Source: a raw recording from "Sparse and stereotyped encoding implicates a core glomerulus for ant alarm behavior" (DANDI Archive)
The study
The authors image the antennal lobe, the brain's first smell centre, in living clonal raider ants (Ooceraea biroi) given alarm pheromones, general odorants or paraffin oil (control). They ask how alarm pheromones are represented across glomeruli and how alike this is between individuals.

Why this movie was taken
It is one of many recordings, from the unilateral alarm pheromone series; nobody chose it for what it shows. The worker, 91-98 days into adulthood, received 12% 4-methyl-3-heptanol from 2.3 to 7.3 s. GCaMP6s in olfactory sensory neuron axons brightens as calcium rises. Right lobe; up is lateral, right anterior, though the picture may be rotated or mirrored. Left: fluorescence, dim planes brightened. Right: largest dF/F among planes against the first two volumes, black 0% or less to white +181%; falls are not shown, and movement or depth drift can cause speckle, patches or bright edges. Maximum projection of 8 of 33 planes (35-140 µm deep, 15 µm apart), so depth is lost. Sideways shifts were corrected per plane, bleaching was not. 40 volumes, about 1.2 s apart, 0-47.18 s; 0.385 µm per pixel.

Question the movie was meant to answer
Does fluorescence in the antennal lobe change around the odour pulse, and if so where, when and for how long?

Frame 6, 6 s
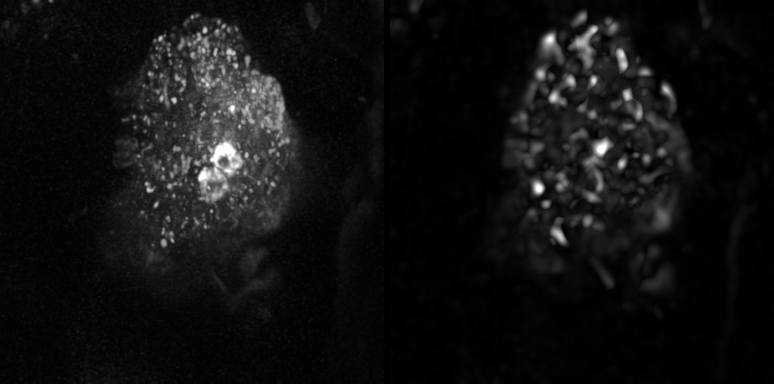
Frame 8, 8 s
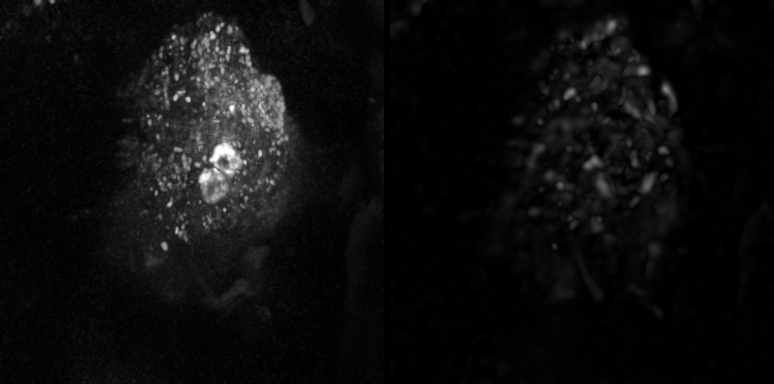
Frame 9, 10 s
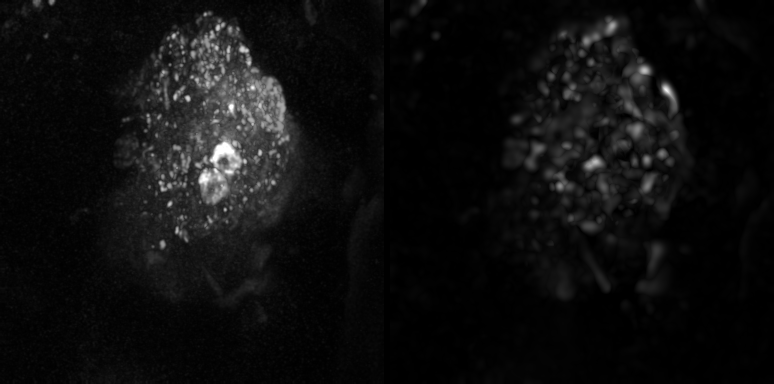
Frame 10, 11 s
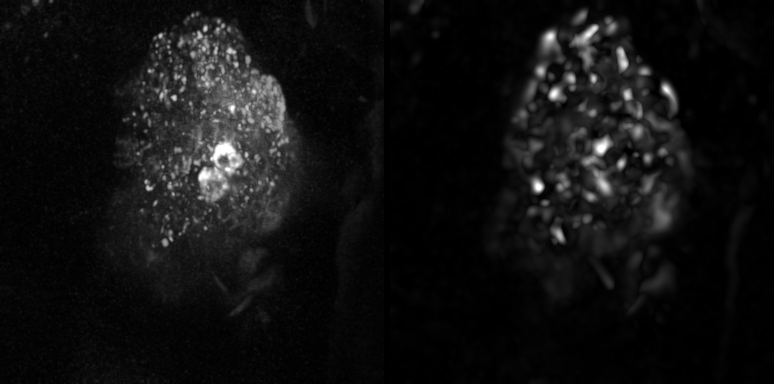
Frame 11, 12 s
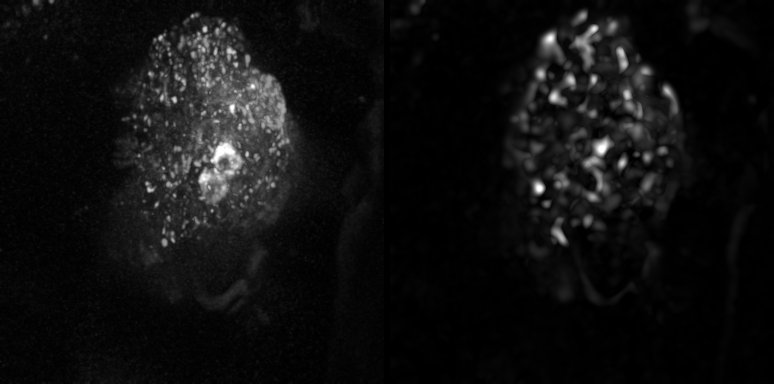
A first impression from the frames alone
One small set of terminals rises after the pulse begins and stays raised for tens of seconds. dF/F goes from about 14% at 5 s to about 60% at 10-11 s, 46% at 18 s, 28% at 34-35 s and 10-16% at 44-47 s. It survives the collapses at 8, 21 and 33 s, when most other signal falls. GCaMP6s normally decays over a second or a few seconds, so the indicator alone does not explain a half-fall of about 23 s. Inference: lingering odorant, continued receptor neuron firing or slow calcium extrusion prolongs the input. A prolonged alarm signal at the first synapse would matter for how long the colony stays alarmed. Drift and bleaching remain rivals.

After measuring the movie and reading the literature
One ant smell spot outlasts the alarm scent
In a live ant's smell centre, one tiny spot lights up around the end of a five-second puff of alarm scent and takes until roughly half a minute into the recording to fall to half, and it does so in all three recordings of that ant, but why it fades so slowly is not known.

A clonal raider ant worker smelled a five-second pulse of the alarm compound 4-methyl-3-heptanol. One small patch of sensory terminals beside the lower central glomerulus brightened and faded slowly. What is missing comes first: no paraffin-oil movie, no separate depth planes and no measure of the odour plume were available, so cause is untested.

The main recording is poor evidence alone. Its focus flips, and many bright spots flip with it: one reads 144, 142, 9, 12 and 138% in successive volumes. The patch climbs from 14% at 4.8 s to 61% at 10-12 s, is 28% at 34-35 s and ends within baseline uncertainty. At matched focus it shows the largest rise in the lobe, +54% against a 99th percentile of 23%. Its raw fluorescence ratio is near noise in this movie.

The same ant's other recordings decide it. In the steady 3% movie a site 1.8 µm away after registration is flat before odour, peaks at 53%, halves at 26.6 s and returns to zero; raw fluorescence agrees. The other 12% trial repeats it within 1.3 µm. The strongest response pixel is there in 3 of 3 recordings of this ant. A similar but unmatched site occurs in 1 of 2 other heptanol ants.

Could the picture have made it? The right panel takes the largest rise among eight planes, hides falls and damps dim pixels. Clipping shortens responses and cannot make this tail; the centroid stays within one pixel. Slow depth drift may still shape the decay in the main movie.

Timing is the weaker part. Of six clean sites in the 3% movie, four halved by 14.5 s and this one at 26.6 s; a late-peaking one halved at 25.4 s. But by raw ratio the best fast site takes 11-13 s from peak to half, close to this site's 13 s. In the other ant the contrast holds, 11-12 against 18-21 s. Later onset and peak are firmer than slower decay. An apparent lengthening with dose vanished in raw ratios, and an apparently slow ethanol spot was not reliable, so I use neither.

Prolonged drive from residual odorant or slow receptor shut-off is my best guess (inference, about 50%); delivery and clearance, or slow calcium removal, remain open. The source paper was unread. Its companion, by caption, plots time series for two alarm glomeruli, including this dataset's ants, so similar tails may already be shown. Prolonged, glomerulus-dependent calcium in sensory axons is known in Drosophila. The patch is a real response, repeated within one ant: a new case of a known kind.

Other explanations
1. Depth drift or focus switching as the whole account, about 6%: it explains many bright patches in this movie, but not a rise at matched focus, the same site in 3 of 3 recordings, or the steady 3% movie. Slow drift out of a plane could still shape the decay.
2. Slow odour delivery and clearance as the main cause of the timing, about 25%: companion Methods give a 3 s delay; even faster sites take about 11-13 s to halve by raw ratio. Different onsets within one movie then need receptors of different sensitivity.
3. Slow calcium removal or GCaMP buffering in terminals, about 17%: not excluded; similar raw decay in the 3% fast site allows a shared indicator component.
4. Bleaching: may shorten the apparent decay (left-panel mean falls 25.1 to about 22 in the 3% movie) but cannot make the rise.
5. Mechanical or valve response: low, but untested because no paraffin-oil movie was available.

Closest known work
Nearest in preparation, PMC11265976 (opened): same species, indicator, compound and laboratory; sparse responses to 4-methyl-3-heptanol with plotted time series. Differs: no statement found on a tens-of-seconds heptanol tail. Left as new: only the explicit description and timing of this tail in one ant.
Nearest in phenomenon, PMC5960692 (opened): Drosophila sensory axons have on, off and prolonged responses that depend on odour and glomerulus, with near-square pulses checked by photoionisation detector. Differs: fly, general odorants, 20 s recordings.
PMC4994068 (opened): higher concentration prolongs Drosophila sensory firing after the pulse; lingering odour or intracellular cascades left unresolved. Differs: seconds, electrical and voltage recordings.
PMC2841603 (opened): Camponotus projection neurons with varied time courses, return over several seconds, some prolonged tonic parts. Differs: second-order cells.
PMC9941220 (opened): alarm behaviour over minutes; no neural data in the passages read.

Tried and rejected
Bright speckle as odour response: rejected, it switches with focus. Exponential fits: unconstrained or with strongly negative baselines, so half-maximum times are used. Longer response at higher dose: withdrawn after raw ratios. "Neighbours shut off in half the time": narrowed, true by dF/F but largely a clipping effect for the 3% fast site. I tested clipping by subtracting 10-20% and clipping again: a weak site moves from 14.5 to 10.9 s, the 3% patch site from 26.6 to 24.2 s and the main patch from 35.1 to 29.0 s, so clipping shortens responses and does not create the long tail. Ethanol slow spot as proof that persistence is general: withdrawn. Survival of the focus collapses: kept for 8, 21 and 33 s; values at 41-44 s (11-19%) are within baseline uncertainty. A second same-ant site inside the lower central glomerulus at 3% is noisy, and its raw ratio never falls to half, disagreeing with dF/F.

